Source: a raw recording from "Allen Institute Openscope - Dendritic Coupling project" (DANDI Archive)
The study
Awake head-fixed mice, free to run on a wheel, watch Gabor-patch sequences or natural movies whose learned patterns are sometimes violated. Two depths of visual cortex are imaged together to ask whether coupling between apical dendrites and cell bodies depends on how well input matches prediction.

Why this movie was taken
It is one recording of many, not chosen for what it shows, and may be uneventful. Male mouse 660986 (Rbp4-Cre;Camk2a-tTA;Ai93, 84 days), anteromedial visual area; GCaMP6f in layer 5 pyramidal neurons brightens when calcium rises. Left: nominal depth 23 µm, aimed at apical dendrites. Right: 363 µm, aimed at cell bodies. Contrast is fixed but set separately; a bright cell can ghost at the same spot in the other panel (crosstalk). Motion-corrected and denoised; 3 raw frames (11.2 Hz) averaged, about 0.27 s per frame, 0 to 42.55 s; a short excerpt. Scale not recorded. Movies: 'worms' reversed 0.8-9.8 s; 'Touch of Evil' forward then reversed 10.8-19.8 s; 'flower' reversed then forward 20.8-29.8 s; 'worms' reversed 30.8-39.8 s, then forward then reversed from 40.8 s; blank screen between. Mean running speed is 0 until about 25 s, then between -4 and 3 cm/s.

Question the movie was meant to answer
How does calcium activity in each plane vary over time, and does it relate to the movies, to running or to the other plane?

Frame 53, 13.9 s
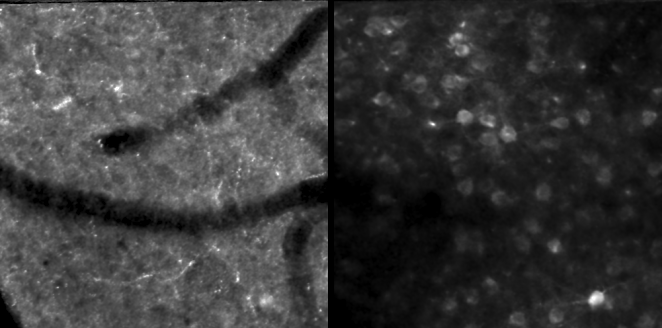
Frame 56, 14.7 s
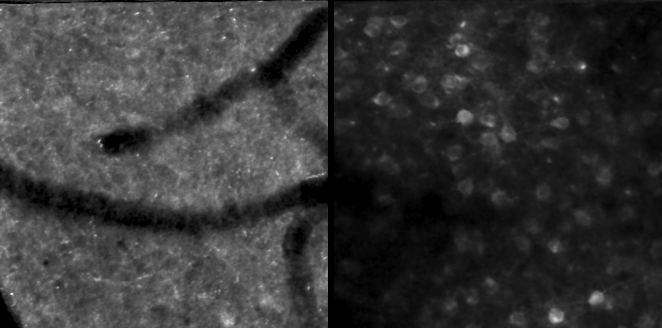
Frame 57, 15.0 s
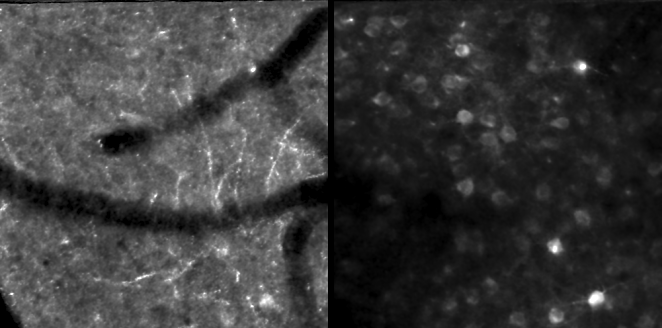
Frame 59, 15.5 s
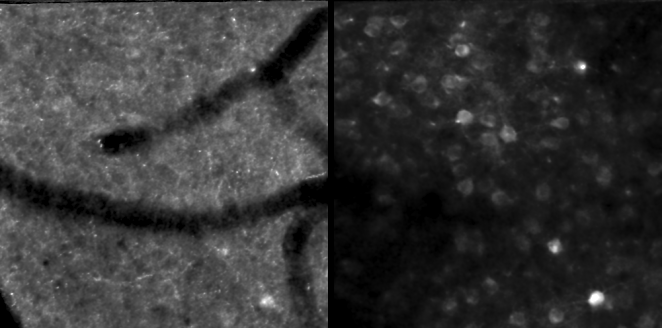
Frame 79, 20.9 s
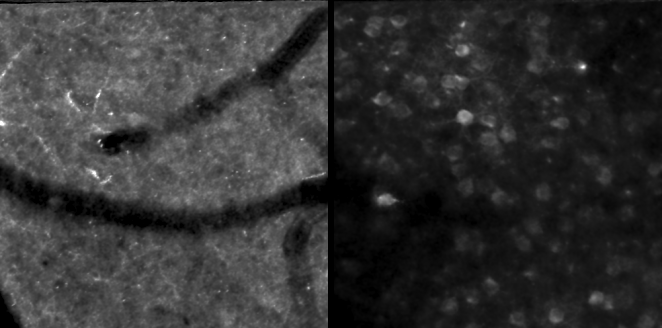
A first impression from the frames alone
One tuft and one soma light together three times, with increasing size and duration. Seen: the same limbs brighten in the same frame as the same lower-right soma at 13.9, 15.0 and 30.5 s, weakest at 13.9 s and longest at 30.5 s. At 30.5 s the primary limbs visibly converge on one point. These limbs never light strongly without this soma. Inference: they are probably one neuron, and the paired change in size in both compartments suggests graded rather than all-or-none coupling. The soma lies about a third of the field to one side, so an oblique trunk or a shared drive to two cells remains possible.

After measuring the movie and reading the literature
A dendrite tree flashes with one deeper cell
In a 43-second clip, one set of fine branches near the brain surface lit up in all three large flashes of one deeper nerve cell and was not recognised at any other time, so the two are probably parts of the same neuron, although the connecting stem cannot be seen.

The decisive tests, tracing the trunk and analysing the full unclipped session, cannot be run here, so shared identity stays an inference.

Layer 5 pyramidal neurons send an apical dendrite to the brain surface, where it spreads into a tuft. Here one tuft, converging at the lower vessel, lights with one deep soma in 3 of 3 large somatic events, at 13.9, 15.0 and about 30.5 s. With the crosstalk spot masked, the tuft pattern matches the first two events at 0.50 and 0.56 and never exceeds 0.11 outside the soma's events.

The match is specific, but rests on little. Of 76 active cell-like regions, 9, 7 and 10 rise in the three events and 1 joins all of them; random placement finds such a cell in 2.8% of cases. The first two events are 1 s apart, so there are effectively two episodes. Frame-to-frame changes correlate at 0.74, above all 145 time shifts, whereas slow raw traces fail that control (6.9%). Of 12 limb segments lit at 15.0 s, 6 follow the soma elsewhere (r 0.75-0.92) and 6 do not, so separate neurons flashed together in that event.

One neuron is the likeliest reading (about 75%); the main rival is shared drive to two cells (about 23%). A cell almost beneath the convergence point stays quiet in the third event, so it is unlikely to be the parent. Crosstalk does not explain the limbs: the deep plane barely changes at their positions. Motion is negligible in sampled frames. Denoising and 3-frame averaging could alter timing and size, but would not link one tuft to one distant soma. Eight days later the soma was at most weakly active and the tuft was not recognised, so that movie does not test the pair.

Graded coupling is not shown. The first event is smallest in all 6 segments, but growth from second to third holds in only 4 of 6 when limbs are chosen from the second event. The soma is clipped, and two unclipped proxies disagree (1.70-fold, 4.19-fold). Frames of 0.27 s sum unknown spike numbers. A slight tuft rise before the third event (z 3.5 against 1.0 in the soma) is too weak and contaminated to call a lead.

The nearest paper, Francioni and colleagues (PMC6974354), already shows correlated soma-trunk-tuft events, correlated amplitudes and faster dendritic decay in V1 layer 5. The record reports no result, and no paper from this dandiset was found. What remains is one candidate pair in AM.

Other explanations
1. Two cells sharing drive, the tuft's true parent being outside the imaged plane or field (about 23%). For: 9, 7 and 10 of 76 regions rise in the three events; superficial background rises at f53 and f57. Against: only 1 of 76 joins all three, and the unrelated limbs of event 2 drop out in event 3. The cell nearly beneath the convergence point (x220, y248) rises 0.128, 0.464 and 0.016, so it is unlikely to be the parent.
2. Crosstalk (about 1%). The ghost is a round spot, masked in the spatial tests; at the six soma-following limb segments the deep plane rises by at most 0.008 in event 3, against 0.12-0.45 superficially.
3. Motion, focus or denoising (about 1%). Sampled shift at most 0.1 px, and 6 of 12 segments behave independently. Denoised 3-frame averages could smear timing and size, not pair one tuft with one distant soma.
4. Tuft leads soma before event 3: not established. The six segments drift up to z 3.2-3.5 at f112-113 while the soma is at z 0.8-1.0, and to z 5.5 at f52. Other branches dominate the f112-113 image, and denoising or the soma's lower relative sensitivity could contribute.

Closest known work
PMC6974354 (Francioni 2019, passages opened) is nearest. Same: awake mouse, L5 neurons, paired-depth imaging; tuft branches light together (r 0.92); peak amplitudes correlate between compartments (soma-trunk 0.74, trunk-tuft 0.92); dendrite kinetics faster than soma; almost all tuft events seen in the soma. By its caption, Fig. 2C and its supplement 1 plot the amplitude relation. Differs: V1, sparse label, reconstructed neurons, pairs 170 um apart; here AM, dense label, 340 um nominal separation, identity unproven. Left as new: only this one example in AM.
PMC10860604 (passages opened): L5 somata and distal dendrites in V1, not in the same neurons; reviews mixed evidence on coupling.
PMC10192216 (passages opened): dataset for that study; no soma-tuft pairing in the passages read.
Beaulieu-Laroche 2019: not opened, not found in PMC search; cited in PMC6974354 for trunk-soma coupling with GCaMP6f.

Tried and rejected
Raw-trace correlation as proof of pairing: 6.9% of shifts do as well. Raw correlation is as high or higher with the tuft one frame ahead (0.87 against 0.83; 0.91 against 0.90); read as slower somatic decay, because frame changes peak at zero lag. Tuft lead at 29.7 s: weak and contaminated. Cell beneath the convergence point as parent: at most 0.016 in event 3. Candidate at x215, y281 with r 0.85 but range 0.02: a faint patch along the processes radiating from the bright soma in a check (inference). Steady growth over three events: not robust to pixel choice. Automated pair screen across movies: gives no usable base rate. First cross-day registration returned NaN correlations and a wrong right-plane alignment; replaced by local matching.

